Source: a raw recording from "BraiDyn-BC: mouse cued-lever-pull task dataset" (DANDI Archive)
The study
Wide-field calcium imaging of mouse dorsal cortex over 15 sessions in which water-restricted, head-fixed mice learn to pull a lever with the right forelimb within 1 s of a tone and hold it for water. Rest and sensory-stimulation sessions were also recorded.

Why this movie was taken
It is one of many sessions, not chosen for its content: training day 10, awake male VG1-GC#117 (VGluT1-Cre::Ai162, 207 days old; 41 of 278 trials rewarded that session). GCaMP6s in excitatory neurons reports population calcium, not single cells, through intact skull. Olfactory bulbs are at top, visual cortex at bottom, left hemisphere on the left. Left panel: blue-excited fluorescence, fixed contrast. Right panel: blue minus violet dF/F against each pixel's 25th percentile in this clip, -7.3% (black) to +35.3% (white); some vessel signal may remain. The clip covers 0-59.4 s in 199 frames, each averaging 9 raw frames (about 0.3 s), so faster changes are blurred. Scale not recorded. Tones (0.2 s): 3.8, 8.1, 13.1, 17.8, 22.0, 26.5, 32.5, 37.4, 44.9, 53.7 s (all missed) and 58.6 s (pull too short); no water given. Lever pulls: 28.7, 40.9-41.4, 48.1, 49.7-50.2 s. Licks: 41.2, 57.8-58.6 s. Load-sensor body movement is highest at 48-50 s.

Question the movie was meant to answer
How does activity across the dorsal cortex relate to tones, lever pulls, licking and body movement?

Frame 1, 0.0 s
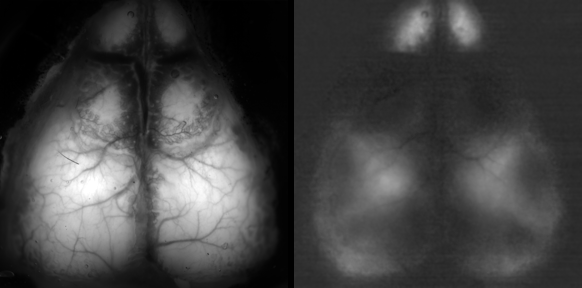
The system is the dorsal cortex of an awake mouse, two hemispheres of interconnected motor, somatosensory, parietal, retrosplenial and visual areas, with the olfactory bulbs in front. Excitatory neurons carry GCaMP6s, which brightens as spiking and synaptic input raise their calcium, so each pixel sums many cell bodies, dendrites and axons. Resting fluorescence mainly reflects expression and optical access through bone and vessels; activity is read from dF/F. Callosal axons and shared thalamic and neuromodulatory input normally keep the hemispheres closely matched. The experiment asks how tones, right-forelimb pulls, licking and body movement, whose motor and touch signals largely cross to the opposite side, recruit this network.

No tone, pull or lick has occurred yet, but the cortex is already active. Calcium is raised in roughly mirror-image patches, probably limb and trunk somatosensory cortex bordering parietal cortex, slightly stronger on the left, and more weakly along the posterior-lateral margin. Frontal motor and midline retrosplenial areas sit near baseline. This looks like spontaneous activity, perhaps linked to posture or small movements. Both olfactory bulbs are strongly raised, possibly from VGluT1-expressing mitral and tufted cells driven by sniffing or odour, though breathing was not given and residual blood signal could contribute.

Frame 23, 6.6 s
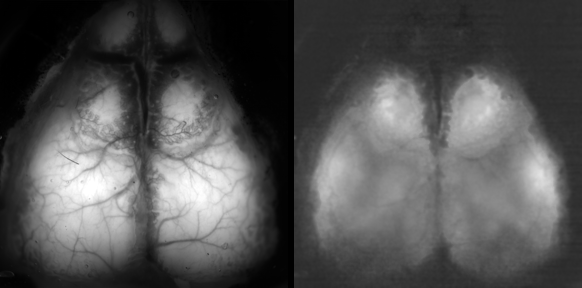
The cortex moves through a sequence of largely mirror-image activity patterns, ending in near-global activation without any pull or lick. While the opening somatosensory-parietal activity is still high, frontal motor and lateral somatosensory neurons join it at 0.6-0.9 s in a small broad surge of about 12-15%, and all of this fades by 1.2-1.5 s. Anterolateral frontal cortex recovers next. At 2.7 s frontal motor and lateral, probably whisker, somatosensory neurons peak together near 20% while limb-trunk cortex stays at baseline. This precedes the 3.8 s tone and load-sensor movement is low (0.2 of the session mean), so neither the tone nor gross body movement explains it; whisking could. Anterolateral cortex, which includes licking- and jaw-related motor cortex in other mouse work, stays active to 3.3 s although no lick was recorded.

At 4.5 s, after the missed tone, only weak bilateral patches appear around limb somatosensory cortex. By 5.4 s, lateral somatosensory and more medial frontal motor cortex rise together, and by 6.6 s most of the dorsal cortex joins, with posterior visual areas weaker. Body movement is raised in the 6-8 s bin (1.4, against 0.2 before), so movement or an arousal change with neuromodulatory drive is a likely cause; a delayed tone effect is possible but unproven. The olfactory bulbs fall below baseline and return to it, so they do not share the cortical surge.

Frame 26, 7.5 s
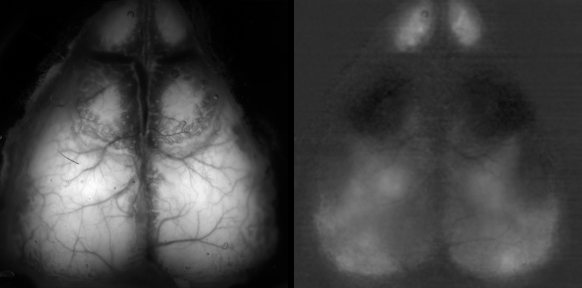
The cortex-wide surge ends and activity shifts backward within about 0.9 s, before the 8.1 s tone and with no pull or lick. Frontal motor and lateral, probably whisker, somatosensory neurons lose most of their extra calcium by 6.9-7.2 s. By 7.5 s, anterolateral frontal cortex lies below its clip baseline on both sides. Withdrawal of shared excitation plus local inhibition could silence these neurons, but because GCaMP6s decays slowly, so quick an undershoot may include incompletely removed blood absorption after the surge.

Limb-trunk somatosensory and adjoining parietal cortex stay active, with a focus stronger on the left from 6.9 s, while posterior, probably visual, cortex becomes more active than at 6.6 s. The olfactory bulbs rise steeply from 6.9 s. This closely resembles the opening pattern, suggesting that the network returns to a recurring state in which bulbs and limb-trunk cortex are raised together while frontal cortex is low. The load sensor averages 1.4 times the session mean over 6-8 s, against 0.2 just before, so body movement or posture, with linked sniffing or arousal, may drive the switch.

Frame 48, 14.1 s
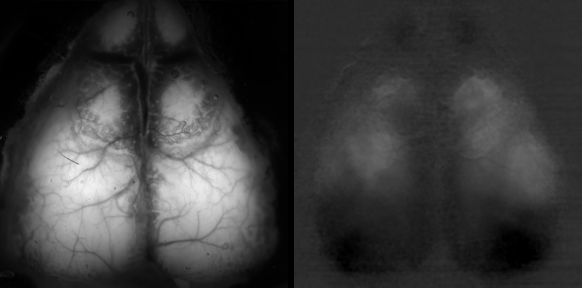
The cortex swings between quiet and active states, with visual and frontal-somatosensory areas taking turns and no pull or lick. The frontal depression, already present before the 8.1 s tone, has spread by 8.7 s across motor and lateral somatosensory cortex on both sides, so the tone did not start it. These areas joined the 6.6 s surge about 2 s earlier, so post-surge inhibition or delayed blood inflow not fully corrected could both contribute. They return near baseline by 9.6 s.

From 10.8 s visual cortex is strongly active, peaking near 25% at 11.1 s, with retrosplenial and weaker frontal activation. It then falls below baseline by 12.0 s, while medial frontal motor and probably whisker somatosensory cortex rise to about 9% at 12.3 s. From 13.5-13.8 s, after the missed 13.1 s tone, frontal and somatosensory neurons become more active, especially on the right. The load sensor is nearly still from 8 to 14 s (0.1-0.2), so these swings are spontaneous or reflect movements it misses, such as whisking.

The bulbs stay high until 8.1 s and are back at baseline by 8.7 s while frontal cortex is still low, falling together with limb-trunk cortex. They therefore track limb-trunk activity better than they oppose frontal cortex.

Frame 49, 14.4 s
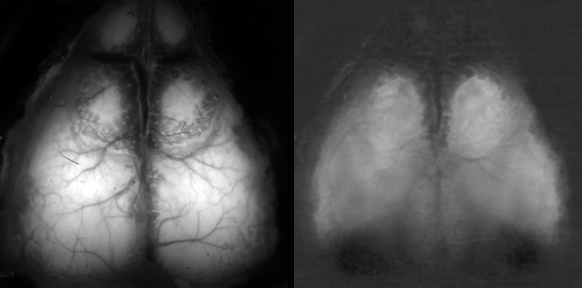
Another near-global surge now sweeps the dorsal cortex: within 0.3 s, excitatory neurons in motor, somatosensory, parietal and, more weakly, retrosplenial cortex raise their calcium together. At 14.1 s the activity was patchy and stronger on the right; by 14.4 s medial motor cortex has filled in on both sides and the hemispheres nearly match, with right frontal cortex still slightly ahead. So broad and fast a rise suggests shared thalamic or neuromodulatory drive, with callosal axons helping to even out the two sides. Blood flow usually changes more slowly, so this onset is probably mostly neural.

Posterior visual cortex stays below baseline and the olfactory bulbs near it, so the drive is not uniform. The surge comes 1.3 s after the missed tone, against 2.8 s for the 6.6 s surge. This loose timing argues against a direct auditory response, though a delayed tone effect remains possible. Both surges fall in 2 s bins when the load sensor moves from near stillness to about the session mean (1.1 here), so an arousal shift or the start of a movement is more likely. No pull or lick accompanies it.

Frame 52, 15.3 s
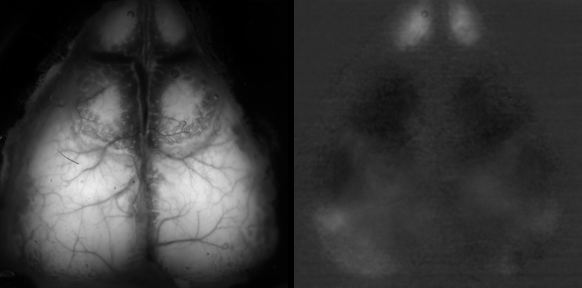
The 14.4 s surge collapses, and the network runs through nearly the same ending as after 6.6 s. At 14.7 s motor cortex is already losing calcium while limb-trunk somatosensory and adjoining parietal cortex hold theirs. By 15.0 s those areas and the posterior-lateral margin outlast most of frontal cortex, and by 15.3 s motor and lateral, probably whisker, somatosensory neurons sit below baseline on both sides. Visual cortex recovers from its dip, with weak activity now strongest along the left posterior-lateral edge.

No tone, pull or lick falls in this interval, so the repeat suggests an internally timed cycle or a recurring body movement, which the load sensor registers at about the session mean in both cases. Loss of shared drive plus local inhibition could end it, but GCaMP6s decays slowly, so the undershoot probably includes some residual blood signal.

The bulbs begin rising at 14.7 s, while cortex is still high, as they did at 6.9 s. They did not rise after the 0.9 and 2.7 s peaks, so they do not simply follow frontal activation; sniffing linked to the movement could explain the difference.

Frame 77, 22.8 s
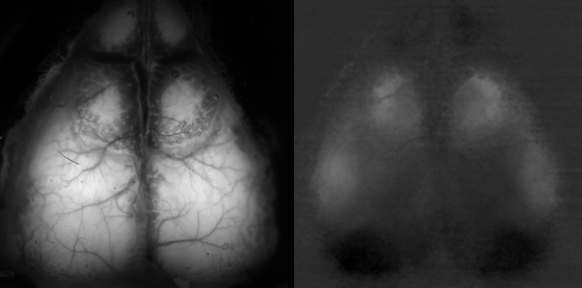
The cortex passes from a posterior-dominated state to a whisker-frontal one, again without a pull or lick. Limb-trunk cortex, near baseline at 15.3-15.6 s, is reactivated from 15.9 s and stays raised with parietal, retrosplenial and visual cortex to about 17.1 s, while the bulbs climb again to peak at 16.8 s. The load sensor averages 1.8 over 16-18 s, so body movement could drive both. By 17.7 s, before the 17.8 s tone, most of this has faded and frontal motor and lateral somatosensory cortex have sunk to about -5%, from lost drive, inhibition or some blood signal.

By 19.2 s frontal cortex recovers. At 19.5-20.1 s visual cortex activates almost alone, reaching about 27% on the left and 15% on the right at 19.8 s, with little body movement (0.2 or less); self-motion is an unlikely cause, and something seen is possible. The bulbs are below baseline from 19.5 s. Probable whisker and motor cortex peak together from 21.6 s, before the 22.0 s tone, fitting spontaneous whisking. By 22.8 s whisker cortex wanes, frontal activity persists, and visual cortex is deeply depressed on both sides. Sound can inhibit mouse visual cortex in other work, but it also dipped at 12.0 s, well after any tone.

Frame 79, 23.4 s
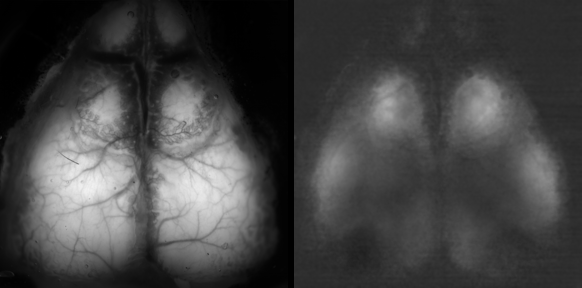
Excitatory neurons in frontal motor and lateral, probably whisker, somatosensory cortex are recruited again on both sides, reversing the lateral decline seen at 22.8 s. By 23.1 s motor activity has spread medially and lateral cortex has brightened; by 23.4 s both are stronger, while limb-trunk and parietal cortex between them stay near baseline. Reciprocal whisker sensory-motor connections could couple these areas during whisking, with callosal axons helping to match the hemispheres.

The visual depression lifts over about 0.6 s, roughly half of it in the first 0.3 s, probably too fast for blood flow alone, suggesting released inhibition or returning excitation. Retrosplenial and medial visual neurons rise weakly, while the left posterior-lateral area lags below baseline.

This pairing resembles the 5.4 s pattern. It comes 1.1-1.4 s after the missed 22.0 s tone, but the similar peak before that tone leaves spontaneous facial movement or arousal equally plausible; the load sensor is nearly still (0.2). The bulbs edge above baseline as frontal cortex rises, again weakening any fixed opposition.

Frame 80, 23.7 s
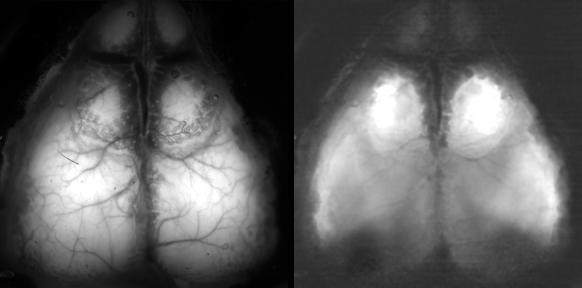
A further broad surge erupts from the whisker-frontal state. Within 0.3 s, excitatory neurons in frontal motor cortex gain so much calcium that cores on both sides pass the top of the dF/F scale. Lateral, probably whisker, somatosensory cortex also rises steeply. Limb-trunk and parietal cortex, near baseline at 23.4 s, gains nearly as much (about 15%), and retrosplenial cortex about 12%. A gain this even across frontal, lateral and limb areas points to a shared thalamic or neuromodulatory drive added on top of the existing frontal-whisker activity rather than to selective growth of that loop; vigorous whisking could accompany it.

Posterior visual cortex is again largely excluded: it gains only 1-2%, and the left posterior-lateral area stays at or below baseline, so the release from depression noted at 23.4 s is incomplete. The bulbs rise only slightly.

The surge comes 1.7 s after the missed 22.0 s tone, without a pull or lick and in a bin with little load-sensor movement (0.2). The sampled frames after the 8.1 and 17.8 s tones showed no comparable surge, which further weakens a fixed auditory response and favours fluctuating arousal or facial movement.

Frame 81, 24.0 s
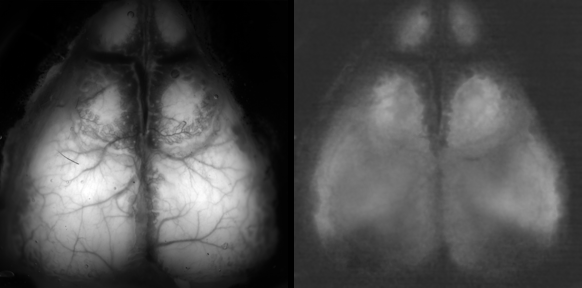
The 23.7 s surge starts to collapse as abruptly as it erupted, with no tone, pull or lick in this interval. Frontal motor neurons lose most: cores that passed the top of the scale at 23.7 s are now at roughly half of full scale or less, though still above baseline. Probable whisker cortex also falls but stays raised, more on the right, while limb-trunk, parietal and retrosplenial areas lose less, so activity evens out across the cortex. Withdrawal of shared drive plus local inhibition probably ends it. GCaMP6s usually decays more slowly than this, but the fall is nearly as large in the blue-excited fluorescence before correction (motor cortex about 35% to 14%), so residual blood or movement signal can account for only a small part of it.

Both olfactory bulbs rise clearly while cortex is still active, as at 6.9 and 14.7 s. In all three cases limb-trunk cortex outlasts frontal cortex as the bulbs rise, so the bulbs may be tied to limb-trunk activity, perhaps through body movement with linked sniffing. The left posterior-lateral visual depression eases toward baseline.

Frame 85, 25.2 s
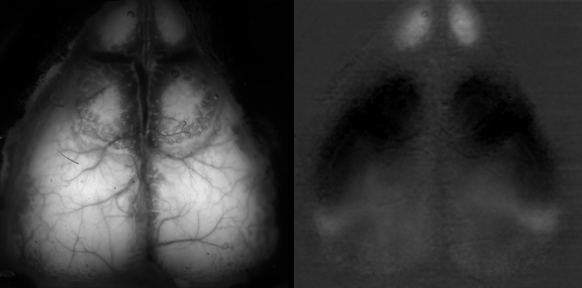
The 23.7 s surge runs into its usual aftermath, with no tone, pull or lick: frontal and lateral, probably whisker, somatosensory cortex pass from raised calcium to a deep bilateral low. Anterolateral frontal cortex drops below baseline first, by 24.6 s. The low spreads medially and back through lateral cortex by 24.9 s, and by 25.2 s its frontal cores reach the bottom of the scale.

Limb-trunk and parietal neurons, which joined the surge, outlast frontal cortex until about 24.9 s, then fade, leaving foci at the posterior-lateral margins. The areas that surged most now fall furthest. Activity-dependent inhibition could cause this, and so could local blood inflow. Comparing blue-excited with corrected signal implies that absorption is strongest at 24.3-24.6 s and already easing as the low deepens, so under-corrected inflow probably explains only part of it.

Visual cortex, released from depression, is weakly active by 24.6 s and then settles. The bulbs rise further to about 24.9 s and stay high, while the load sensor rises from 0.2 to 0.8 in the 24-26 s bin.

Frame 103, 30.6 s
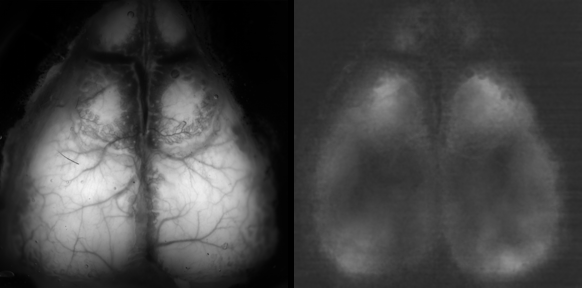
The mouse makes its first pull here, at 28.7 s, but the cortex shows no obvious left forelimb-motor response. The frontal-lateral low persists to 27.3 s, while a weak right posterior-lateral focus, present before the missed 26.5 s tone, strengthens after it. By 27.9 s, before the pull, frontal motor and probable whisker neurons are active on both sides and limb-trunk cortex dips; by 28.2-28.5 s limb-trunk and retrosplenial cortex are rising, also before the pull, as frontal activity wanes. At 28.8 s, limb-trunk, parietal, retrosplenial and visual cortex are broadly raised, yet left frontal and lateral cortex stay lower than right. This frame barely follows the pull, and slow GCaMP6s or a small movement could hide a motor signal.

By 29.7 s, visual neurons are strongly active, especially on the left (about 31% against 17%), while limb-trunk cortex is back at or below baseline. Movement or arousal might raise visual gain, but visual cortex also activated at 11.1 and 19.8 s without a pull. By 30.6 s it wanes as anterolateral frontal cortex rises.

The bulbs fall by 27.9 s and are high again at 28.8 s with no surge between, rising as limb-trunk cortex does, so bulb activation does not require a surge.

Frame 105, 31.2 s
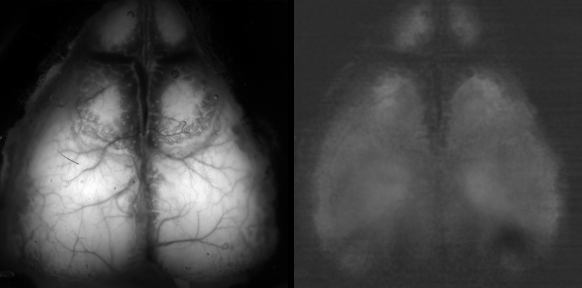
Another cortex-wide surge rises and largely collapses within 0.6 s, with no pull or lick. From the anterolateral frontal activity at 30.6 s, excitatory neurons in motor, lateral somatosensory, limb-trunk, parietal and retrosplenial cortex are recruited together by 30.9 s, strongest frontally. Limb-trunk cortex climbs straight from near baseline to about 15%, which suggests shared thalamic or neuromodulatory drive overriding local inhibition. The surge comes 4.4 s after the last tone and 2.2 s after the pull, further weakening a tone-locked origin.

By 31.2 s more than half of the frontal activity has gone, while bilateral limb-trunk and parietal foci, slightly stronger on the right, outlast it. So quick a loss is faster than GCaMP6s usually decays, but it is equally steep in the blue-excited fluorescence before correction and the image is stable, so it is probably mostly a real fall in calcium.

Posterior visual cortex does not gain: its earlier wave keeps waning through the surge, and by 31.2 s a right posterior-lateral patch falls below baseline, so the earlier left-sided dip is not fixed. The bulbs rise clearly only at 31.2 s, after the frontal peak and alongside the limb-trunk foci.

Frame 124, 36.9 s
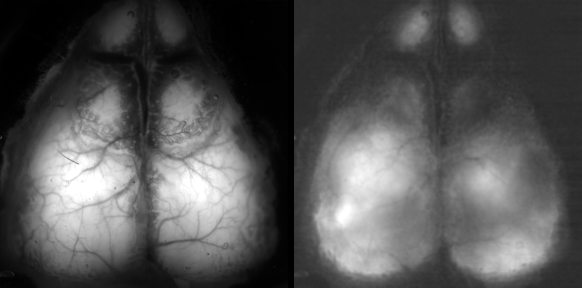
The cortex cycles through opposed regional states, then builds a left-dominated activation unlike the frontal surges. At 32.1 s the usual frontal-lateral low leaves bilateral limb-trunk/parietal foci active. By 33.0 s, 0.5 s after the missed tone, frontal and probable whisker neurons are active instead, a pairing also seen without tones. Limb-trunk cortex then sinks deeply by 34.2 s while midline cortex stays raised; inhibition or delayed local blood inflow could explain this.

After only modest, already left-biased activity at 35.1 s, left somatosensory-parietal neurons rise strongly from 35.4 s with visual cortex on both sides. By 36.9 s a left posterior-lateral focus, perhaps higher visual or auditory cortex, reaches the top of the scale, while frontal cortex is weak. This precedes the 37.4 s tone and no pull is recorded, but body movement rises to 2.4 times the session mean in the 36-38 s bin, against 0.4 before. Movement or touch on the right side could explain the bias; visible vessels suggest some blood or motion signal.

The bulbs drop below baseline by 33.9 s, as limb-trunk cortex does, then rise about 0.3-0.6 s behind it, supporting a link to body movement rather than to a cortical peak.

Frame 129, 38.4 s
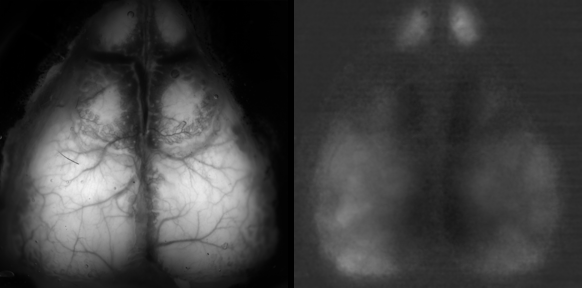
The left-biased posterior activation holds for about 0.6 s and then drains away without a frontal surge. Right limb-trunk and parietal neurons gain calcium by 37.2 s, narrowing the hemispheric difference, perhaps through callosal input or bilateral movement. The left posterior-lateral focus stays at the top of the scale to 37.5 s. It shows no clear gain after the 37.4 s tone and then fades, so it does not behave like a tone response, although clipping could hide a small one.

From 37.8 to 38.4 s activity falls on both sides, limb-trunk cortex losing about three quarters of its signal in 0.6 s. That is nearly as fast as frontal cortex after the surges, so quick loss is not peculiar to them. The tone might have hastened this, but earlier activations ended without one. Medial motor and retrosplenial cortex drop below baseline although they were only modestly active. This weakens the pattern that the most active areas fall furthest and points to regional inhibition or lost drive, with some blood signal still possible.

The bulbs outlast the cortical peak, then the left dims ahead of the right, perhaps reflecting unequal nasal input.

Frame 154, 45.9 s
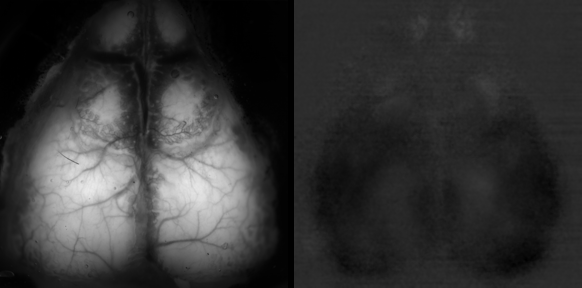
The second pull comes with widespread, mostly bilateral cortical activation, which unlike the first pull includes a strong limb-trunk response. At 39.6 s, over 1 s before it, frontal motor neurons are already active while visual cortex is depressed, and limb-trunk cortex starts rising by 40.2-40.5 s. Near pull onset, at 40.8 s, frontal activity persists with right lateral somatosensory and left posterior-lateral foci. The midline sinus and its branches also brighten, so blood or motion signal contaminates this frame. By 41.7-42.0 s, after the pull and the 41.2 s lick, limb-trunk and parietal cortex peak on both sides, slightly more on the left, with visual cortex and bulbs also high. Touch, proprioception, posture and arousal probably combine; the weak left bias does not isolate a right-forelimb signal.

As this wanes, frontal motor and lateral somatosensory neurons flare briefly at 43.2 s (about 12-17%) with no tone, pull or lick, then a broad low follows at 44.1 s. Anterolateral frontal cortex next rises sharply on both sides, to about 11% at 44.7 s and 23% at 45.0 s, and is largely spent by 45.6 s. The missed 44.9 s tone could have boosted it, but the rise began at about or before tone onset. At 45.9 s lateral and posterior cortex are low, as they were before the tone.

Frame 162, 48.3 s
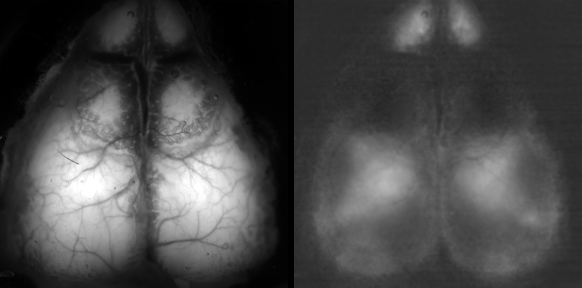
Limb-trunk somatosensory and adjoining parietal cortex build a strong, sustained bilateral activation that starts over 1 s before the 48.1 s pull. The broad low lifts first in frontal motor cortex, weakly, at 46.2 s. By 46.8 s limb-trunk and lateral somatosensory neurons are rising. Activity then concentrates in limb-trunk and parietal cortex as lateral, probably whisker, cortex wanes and frontal motor cortex settles back to baseline by 48.0 s.

Pull feedback cannot have started this. Posture or whole-body movement is more likely: the load sensor rises from 0.2 to 2.0 times the session mean in the 46-48 s bin, as limb-trunk cortex starts to climb, and is highest from 48 s. The left focus strengthens slightly at 48.3 s, as right-forelimb touch or proprioception might do, but it is barely separable from the ongoing rise. The flat frontal signal argues against a large motor-cortex response, although blood inflow may mask a small one, and vessel brightening at 47.4 s suggests some motion or blood signal.

The bulbs rise alongside limb-trunk cortex without a frontal surge, so shared movement or sniffing now explains their timing better than following a surge.

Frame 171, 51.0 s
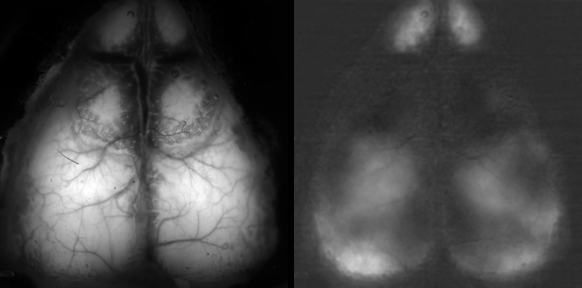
Limb-trunk somatosensory and adjoining parietal neurons stay active on both sides throughout the strongest body movement and the 49.7-50.2 s pull, then lose much of their extra calcium by 51.0 s. Activity that lasts as long as the movement fits continuing touch and proprioceptive input better than a brief pull command, and the decline over 0.6 s is compatible with GCaMP6s decay once that drive weakens. The left focus is only slightly stronger near 50.1 s, so a right-forelimb signal is still not isolated. Frontal motor cortex hardly responds, staying within about 3% of baseline through the pull and returning to baseline by 51.0 s.

Left visual cortex is clearly rising by 49.2 s, before this pull, and stays high as limb-trunk cortex fades; the right follows more weakly. Movement or arousal may raise visual gain, while the left bias could reflect something seen by the right eye, perhaps the moving limb. Midline vessel brightening at 48.6 s is probably motion or blood signal. The bulbs stay high as limb-trunk cortex starts to decline, a short lag like those seen before, so sniffing linked to movement remains a good explanation.

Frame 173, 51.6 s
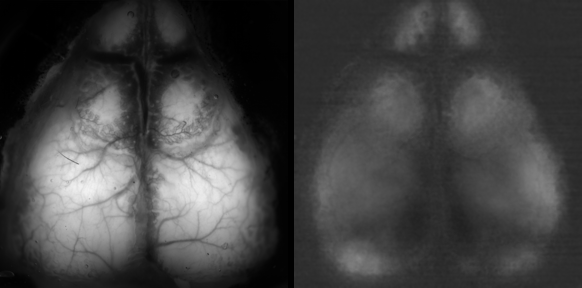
Another broad surge flares from a quiet frontal cortex and is already fading within 0.6 s, with no tone, pull or lick. By 51.3 s, excitatory neurons in frontal motor and lateral, probably whisker, somatosensory cortex have raised their calcium together on both sides, more on the right, with the strongest focus in right lateral cortex. Limb-trunk and parietal cortex, already active, do not gain but go on losing calcium and blend into the wider activation, so this surge is confined to frontal and lateral areas. It comes about 1 s after the pull, as body movement subsides, so a whisking bout or arousal shift is plausible. Its right bias argues against a right-forelimb command.

By 51.6 s most of the gain is lost, while the right lateral focus persists. That fall is again fast for GCaMP6s, but it appears equally in the blue-excited fluorescence before correction, with almost no implied absorption change and a stable image, so the calcium itself probably fell.

Retrosplenial and medial visual cortex stay out and sink slightly, though a waning left posterior visual focus remains. The bulbs fall throughout, together with limb-trunk cortex, so a bulb rise does not reliably accompany a surge.

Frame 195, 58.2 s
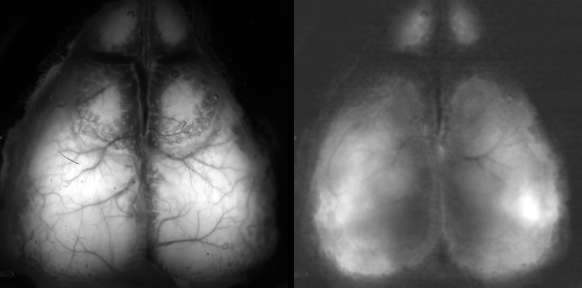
The cortex drops from the 51.3 s surge into a deep low, then builds a slow activation that spreads outward over about 5 s. At 52.5-52.8 s frontal, lateral and even limb-trunk neurons lie below baseline. The low is nearly symmetrical although the surge was right-biased, and little blood absorption is implied at this time, so shared loss of drive or inhibition is the likelier cause.

Limb-trunk and parietal cortex are already raised on both sides at the 53.7 s tone and stronger by 54.9 s, with the bulbs high, so the tone probably did not start this. It accompanies the second-strongest bout of body movement, 5.1 times the session mean over 54-56 s, as the similar pattern did at 48-50 s. By 56.1-57.0 s lateral, probably whisker and mouth, somatosensory neurons join, before the first lick at 57.8 s. Preparatory face movement or arousal could drive this.

Bilateral posterior-lateral foci grow from about 56 s, and the right one reaches the top of the scale by 57.9 s. Most of its rise precedes the first lick, so licking did not start it; movement-related sound or touch is possible. Frontal motor cortex rises only moderately by 58.2 s, so licking shows no dominant frontal signal. Dark vessels and midline brightening indicate some blood or motion signal.

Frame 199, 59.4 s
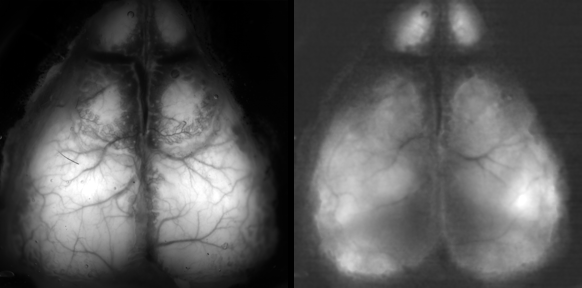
The cortex adds a frontal-lateral surge to its already raised state, around the 58.6 s tone and the end of licking. Frontal motor neurons gain only a little by 58.5 s. By 58.8 s they and lateral, probably whisker and mouth, somatosensory neurons rise sharply on both sides, while medial visual and retrosplenial cortex largely stay out. The tone could have helped trigger this, but licking, movement preparation and arousal overlap, and similar surges arose without tones. The right posterior-lateral focus predates the tone, then enlarges with the surge, so an auditory contribution is possible but not separable.

By 59.4 s frontal and lateral activity wanes, while a left limb-trunk patch stands out more clearly. Right-forelimb feedback could contribute, since this trial's pull was too short, but its time is not listed, and limb-trunk cortex also outlasted earlier surges. The bulbs rise to about 59.1 s and stay high. Overall, cortical state and body movement explain this clip better than tones or pulls.

